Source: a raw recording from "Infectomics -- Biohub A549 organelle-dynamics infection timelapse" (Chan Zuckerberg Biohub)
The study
Live A549 human lung adenocarcinoma cells carrying a fluorescent organelle reporter and a viral-infection sensor are filmed by light-sheet fluorescence and label-free microscopy, with or without virus. The collection was made to follow organelles during infection. With this marker there are nine fields of Zika virus at MOI 5 (well B1) and nine uninfected fields (well A1).

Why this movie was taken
It is one Zika field from well B1, not selected for its content; fields of one well may overlap. Top: fluorescence, green = SEC61B (endoplasmic reticulum), magenta = mCherry infection sensor. From general knowledge, not the record, such sensors are anchored in the endoplasmic reticulum and move to the nucleus once the viral protease cuts them. Bottom: phase of the same field, one plane. 55 frames, 30 min apart, 3 to 30 h after infection (assuming the archive's 'hours post perturbation' marks the first frame); 0.186 µm per pixel. Frames 16 and 29 are empty (black). The fluorescence projection may not span the whole cell depth; contrast is fixed, gamma 0.7, and the brightest parts can saturate. Bleaching, drift and focus are uncorrected.

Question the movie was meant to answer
In cells given Zika virus, do the distribution and brightness of the ER marker and sensor, and the cells' shape and number, change over time, and if so when and in which cells?

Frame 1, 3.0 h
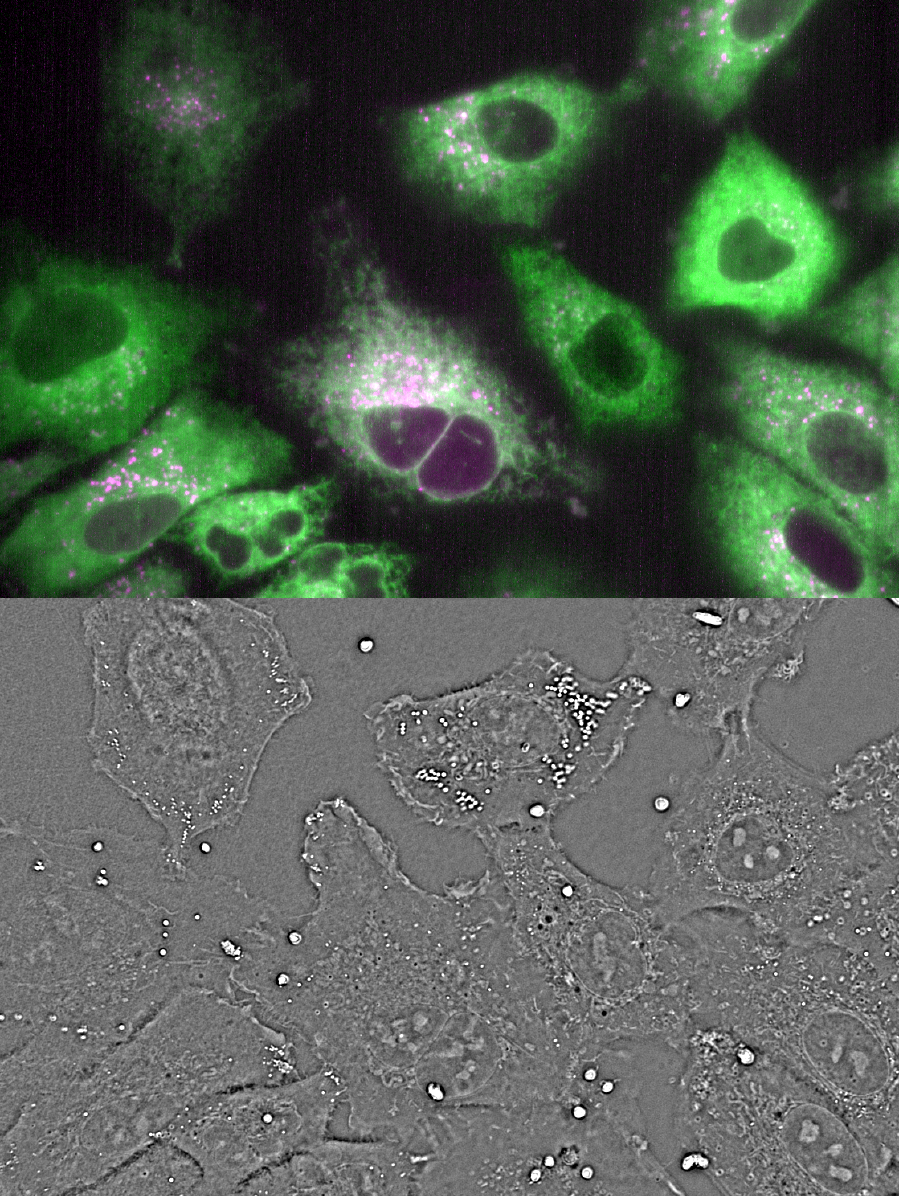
These A549 lung epithelial cells carry SEC61B, a subunit of the translocon through which ribosomes feed new proteins into the ER. It marks a continuous membrane system, from the nuclear envelope to peripheral sheets and tubules. Zika is known to depend on this membrane: its genome is translated there as one polyprotein, the viral NS2B-NS3 protease cuts it on the cytosolic face, and RNA is copied in pockets of remodelled ER. The sensor probably sits on the same membrane, so protease activity should release mCherry into the nucleus, as in a published ER-anchored design [PMC9640912]. The movie asks whether and when that happens, and whether the ER and the cell hold up.

At 3 h the cells look healthy: they are spread, with thin edges, intact nuclei and distinct nucleoli in phase. Their ER fills the cytoplasm and outlines most nuclei, with reporter level differing widely between neighbours. In most cells the sensor follows the ER network and also collects in perinuclear puncta, perhaps lysosomes, where mCherry resists degradation. The central cell, apparently binucleate, has the most sensor, with a weak signal in both nuclei; a neighbour at the lower right also has a faintly positive nucleus. Uninfected cells show nuclear mCherry just as strong at this age, so this is probably basal leakage, and a later rise within each cell will be more informative than nuclear signal alone.

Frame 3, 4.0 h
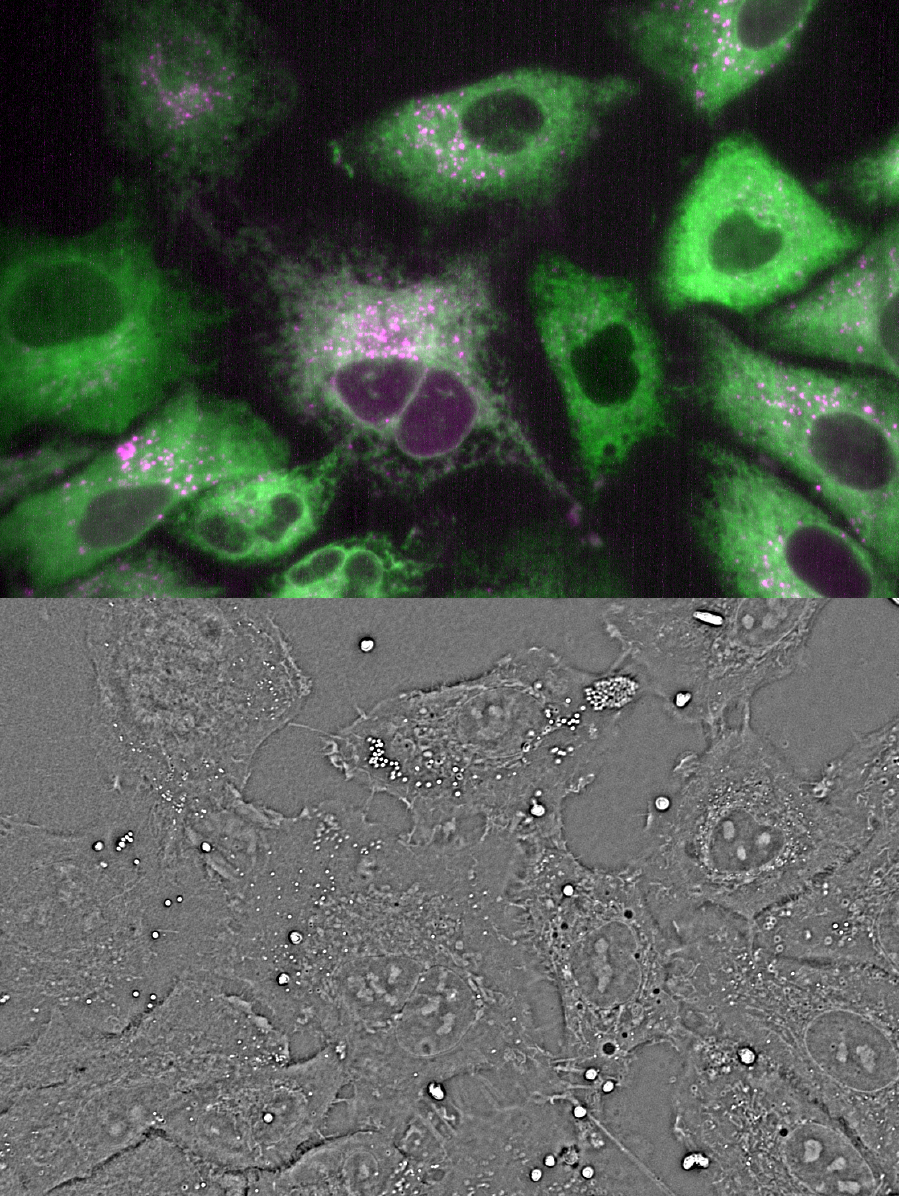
The cells are crawling and reshaping while the sensor stays quiet, so this hour looks like ordinary motility, not a viral effect. The central binucleate cell broadens its narrow front into a wide lamella. Its ER spreads in behind as a looser network, while on the opposite side ER tubules are drawn into a thin process, probably pulled along microtubules or through a retracting tail. The slender neighbour withdraws its upper tip and extends at the opposite end, where the ER bends around a round, phase-dark body, likely a fluid-filled vacuole.

In the upper cell, scattered phase-bright granules, possibly lipid droplets, gather into a tight cluster at one end, which suggests directed transport or being swept along as that edge narrows.

The faintly positive nuclei show no clear rise and no new nucleus turns positive. That fits basal leakage, though an hour is too short to settle it. Sensor puncta persist, and in one lower-left cell some have bunched into a brighter clump. No cell has died or divided.

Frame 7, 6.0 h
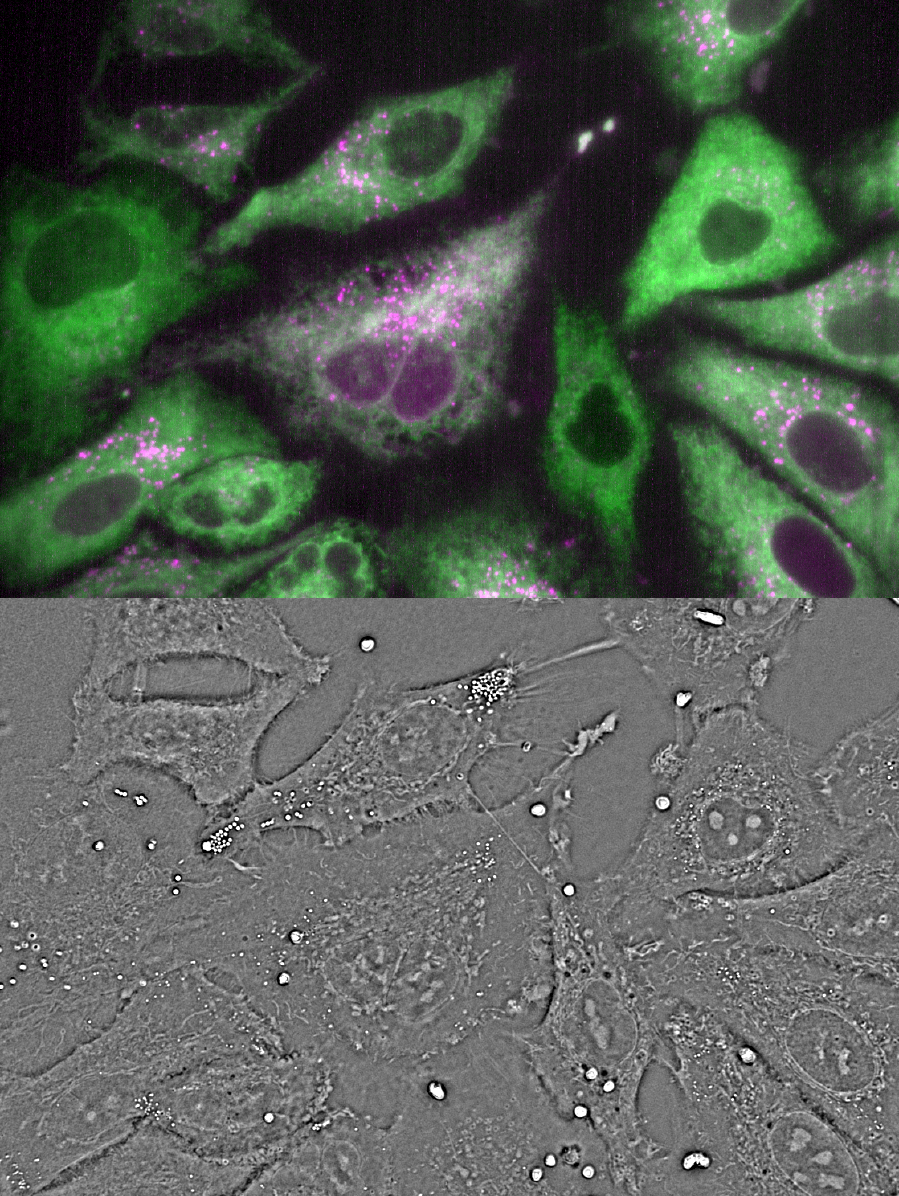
One cell has divided, so at least part of this population is still cycling. The upper-left cell rounded up by 4.5 h, its body already two-lobed and tethered by retraction fibres, and by 5 h two daughters were flattening. At 6 h they still touch at both ends of a lens-shaped gap. Both inherited ER, and puncta are clearest in the lower daughter.

The binucleate cell withdraws its lower-right process and stretches toward the upper right. By 5 h it has a thin thread ending in beads that carry both markers, probably membrane held at an adhesion. ER then fills a broad arm behind the thread, and sensor puncta loosen from their juxtanuclear cluster along it, probably on microtubules.

The upper cell elongates, and its granules now pack at both ends, so narrowing of a single edge cannot explain the earlier clustering; outward transport is likelier.

The two suspected leaky cells have gained at most about a third in nuclear sensor since 4 h and stay within the range of uninfected nuclei, so protease activity is not established.

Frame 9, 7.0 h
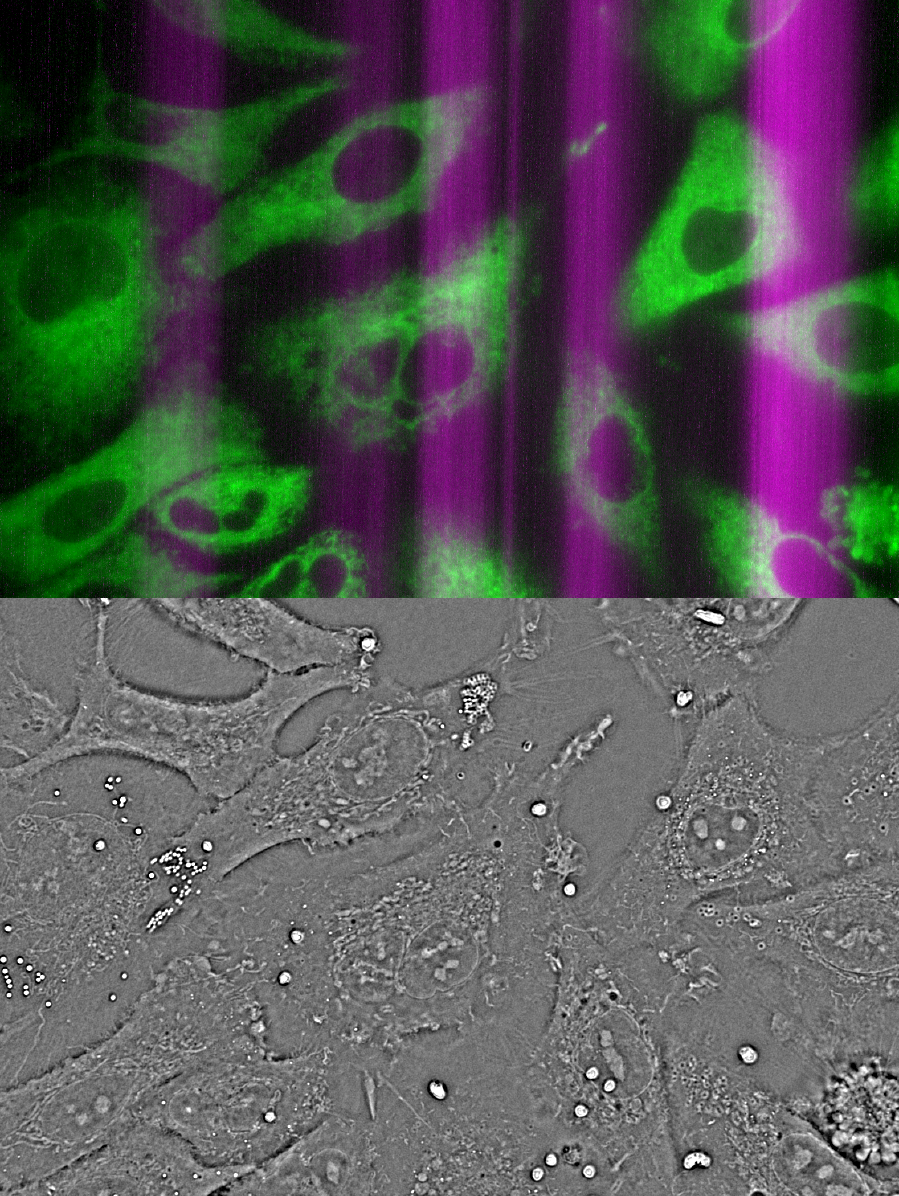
The punctum-rich cell at the lower right collapses between 6.5 and 7 h, probably by apoptosis. Until 6.5 h it was spread with an intact oval nucleus; now it has left bare substrate and contracted into a rough body covered in SEC61B-positive blebs. Such blebs usually form where actomyosin pressure detaches membrane from cortex. Mitotic rounding is less likely, since those cells are typically smoother. Its nuclear sensor had not clearly risen beforehand and 7 h is early for Zika killing, so I cannot blame the virus. Its lower neighbour remains attached.

The daughters pull apart on one side, opening the gap while staying close at the opposite tips. The binucleate cell's thin arm, still joined to the beads at 6.5 h, has since withdrawn, leaving an SEC61B-positive remnant. Its ER looks more open, but a focal-plane shift could explain that.

Sensor is unreadable at 7 h: banding crosses cells and empty ground alike, so neither the lost puncta nor the brighter nuclei indicate protease activity.

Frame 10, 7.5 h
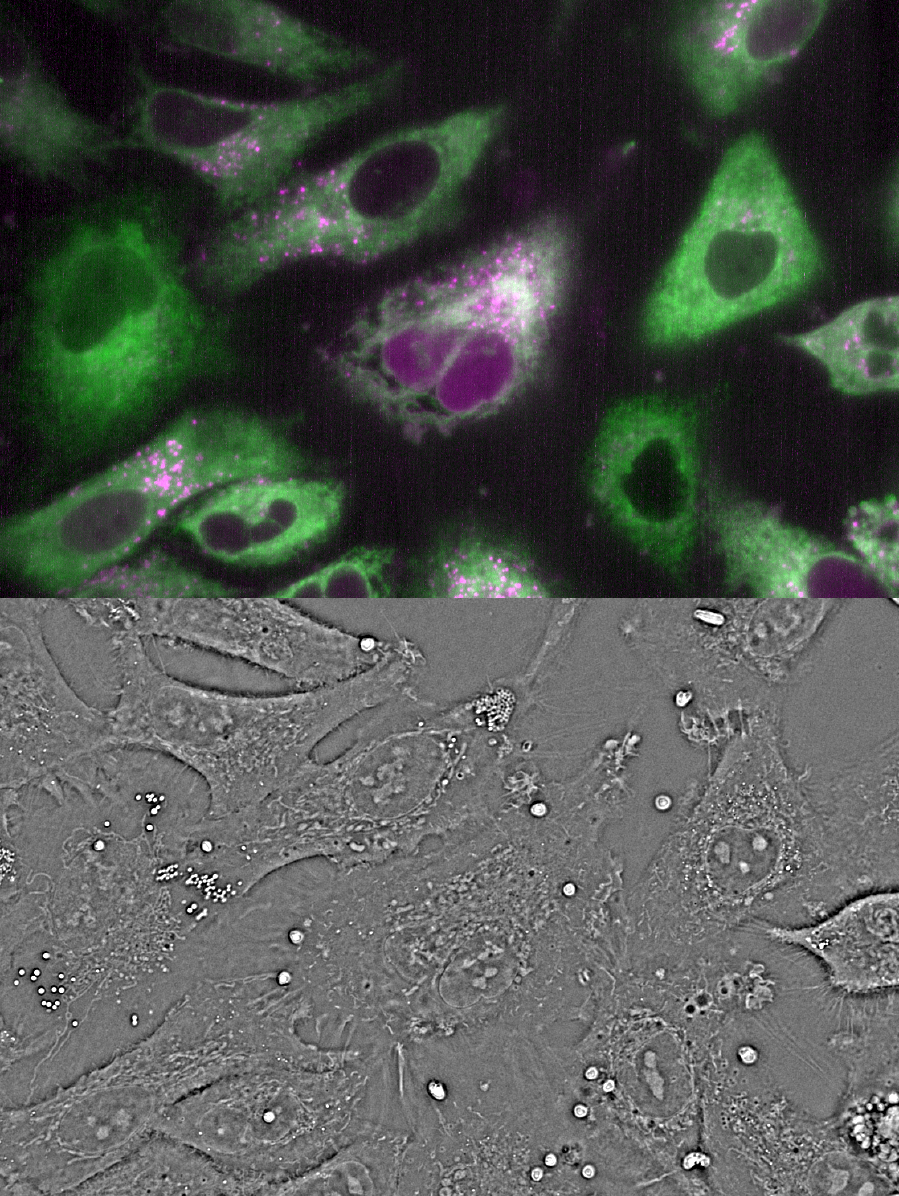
With the banding gone, the sensor reads much as it did before 7 h: clear nuclear mCherry in the binucleate cell and the neighbour of the dying cell, with most other nuclei dark and puncta back in the cytoplasm. The signal therefore still follows the two suspected leaky cells. The binucleate cell's nuclei now stand out more than the weak signal I described at 3 h, so protease activity there is possible, but it needs a sustained rise. Its ER and puncta are also concentrated beside the nuclei, toward its front, perhaps as its thin arm's contents returned.

The right-edge cell contracts abruptly, leaving a thick body on retraction fibres. ER now appears to divide its formerly oval nuclear space, suggesting a folded or lobed nucleus; early mitotic rounding or a stress response remains possible. The collapsed cell stays blebbed and now shows sensor puncta, consistent with continuing death. The daughters' gap has narrowed again, so their separation was not steady.

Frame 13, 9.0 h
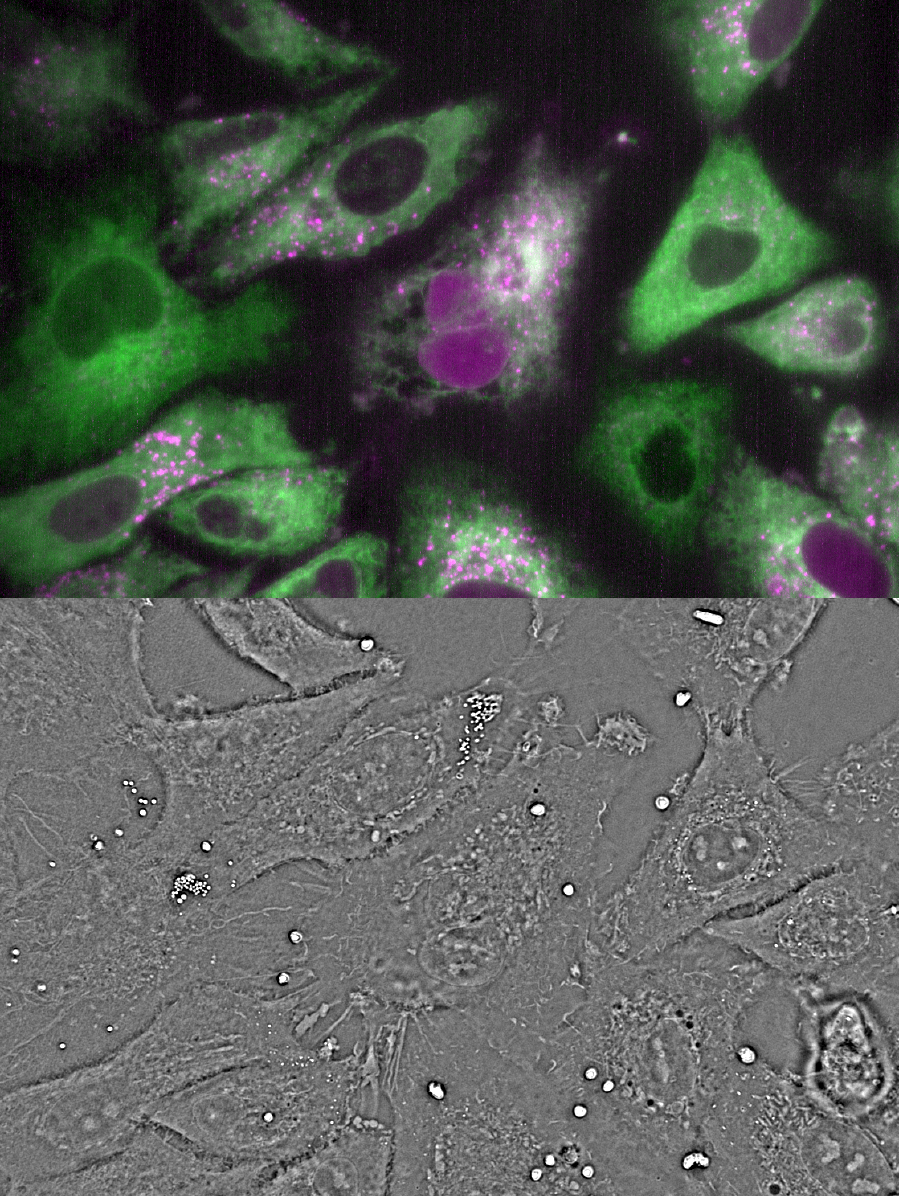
Nuclear mCherry has climbed steadily since about 6 h in the two cells I suspected of leaking, and by 9 h it is about twice its 4 h level in both. Static leakage does not predict a rise, and nuclei in uninfected fields stay flat, so release by viral protease is now likelier. The time fits: a similar dengue sensor began to move at about 8 h [PMC9640912]. Most other nuclei show no comparable rise yet. The binucleate cell's nuclei shift past each other, and its ER is looser behind them, with dark gaps that may be vacuoles.

The right-edge cell survives its contraction: it is nearly spherical at 8 h, then respreads by 9 h into a teardrop with one ER-outlined nucleus. That argues against death and favours a brief contractile episode. No sister appears, though one could lie outside the field, so division isn't fully excluded.

The collapsed cell carries large SEC61B-rich blebs until 8.5 h, but at 9 h most are gone and its body is smoother, with dimmer ER. Probably blebs were shed or drawn back as death advanced; partial recovery is possible, so I hold "apoptosis" more loosely.

The upper-left daughters now separate at one end while their other tips stay close.

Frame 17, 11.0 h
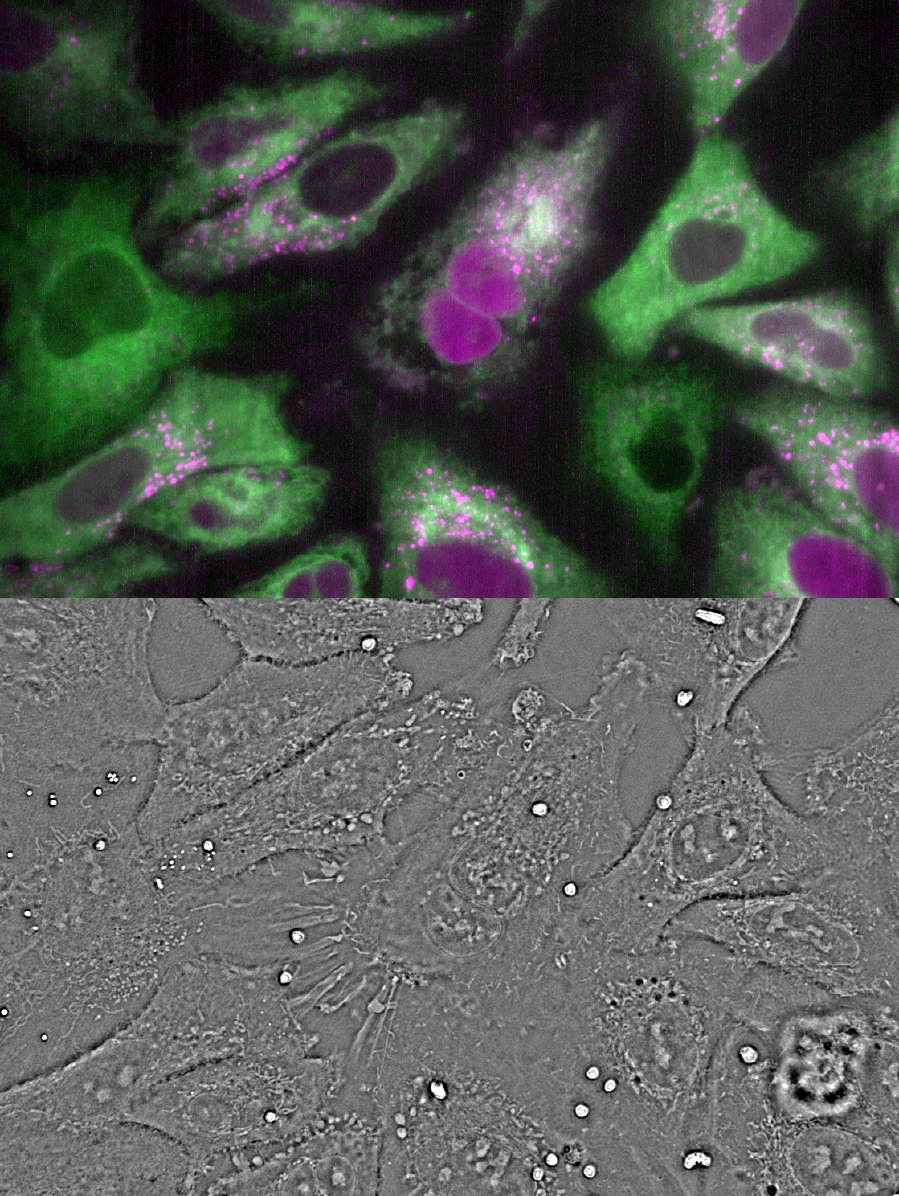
Nuclear sensor is no longer confined to the first two cells. The binucleate cell's nuclei, now pressed together with ER between them, are more than twice as bright as at 4 h, and the lower-right cell's keeps rising. The top-right nucleus strengthens and the lower daughter's becomes faintly positive, while the nuclei of the triangular and dark-centred cells change little or not at all. Uninfected nuclei stay flat and darker than their cytoplasm at this time, so release by viral protease explains this better than leakage, although focal depth may add to it in the fainter cells. The bottom-centre cell is also strongly positive, but mainly because its nucleus has moved into view.

The upper cell's end-clustered granules scatter progressively from 9.5 h, so their clustering was reversible, probably reflecting altered transport. Uninfected cells hold similar clusters and lose them over the same hours, so this need not be viral.

At the lower right, a spread, punctum-rich cell with a positive nucleus overlaps the rough collapsed body. Probably a neighbour has crawled beneath it, in which case I may have wrongly assigned some puncta to the dying cell. The respread teardrop cell is elongated and shows two nuclear lobes, or two nuclei, correcting my single-nucleus reading and keeping failed division possible.

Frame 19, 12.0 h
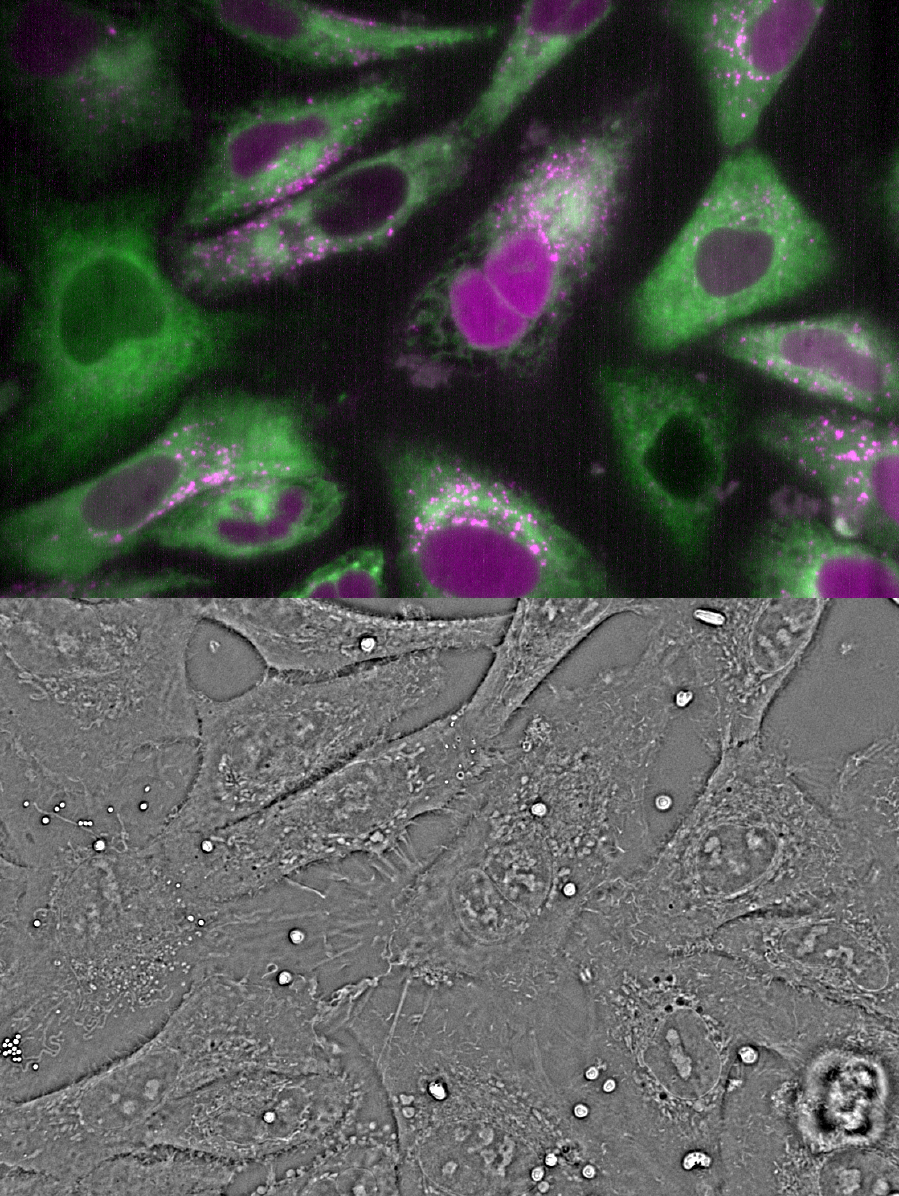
The sensor is now accumulating in more nuclei. The lower daughter's nucleus is clearly mCherry-positive, about twice its 9 h level, while the upper cell lying beside it stays at its starting level. The lobed nucleus of the small lower-left cell also strengthens, and the top-left corner nucleus comes faintly into view. The binucleate cell's nuclei are brighter still, about three times their 4 h level. Several cells rise within themselves while uninfected nuclei stay flat and darker than their cytoplasm, so static leakage no longer fits and viral protease release is the likeliest cause. The dark-centred and large left cells stay negative, but they show few sensor puncta, so they may simply lack sensor rather than virus.

The binucleate cell's ER remains a loose network behind its nuclei, without clear collapse. The teardrop cell's nuclear lobes now share one continuous outline, so a single folded nucleus is likelier than failed division. The collapsed cell retains only an SEC61B-bright fragment and dim debris, which supports death over recovery. At the top, a slender cell extends until it meets the upper cell's tip.

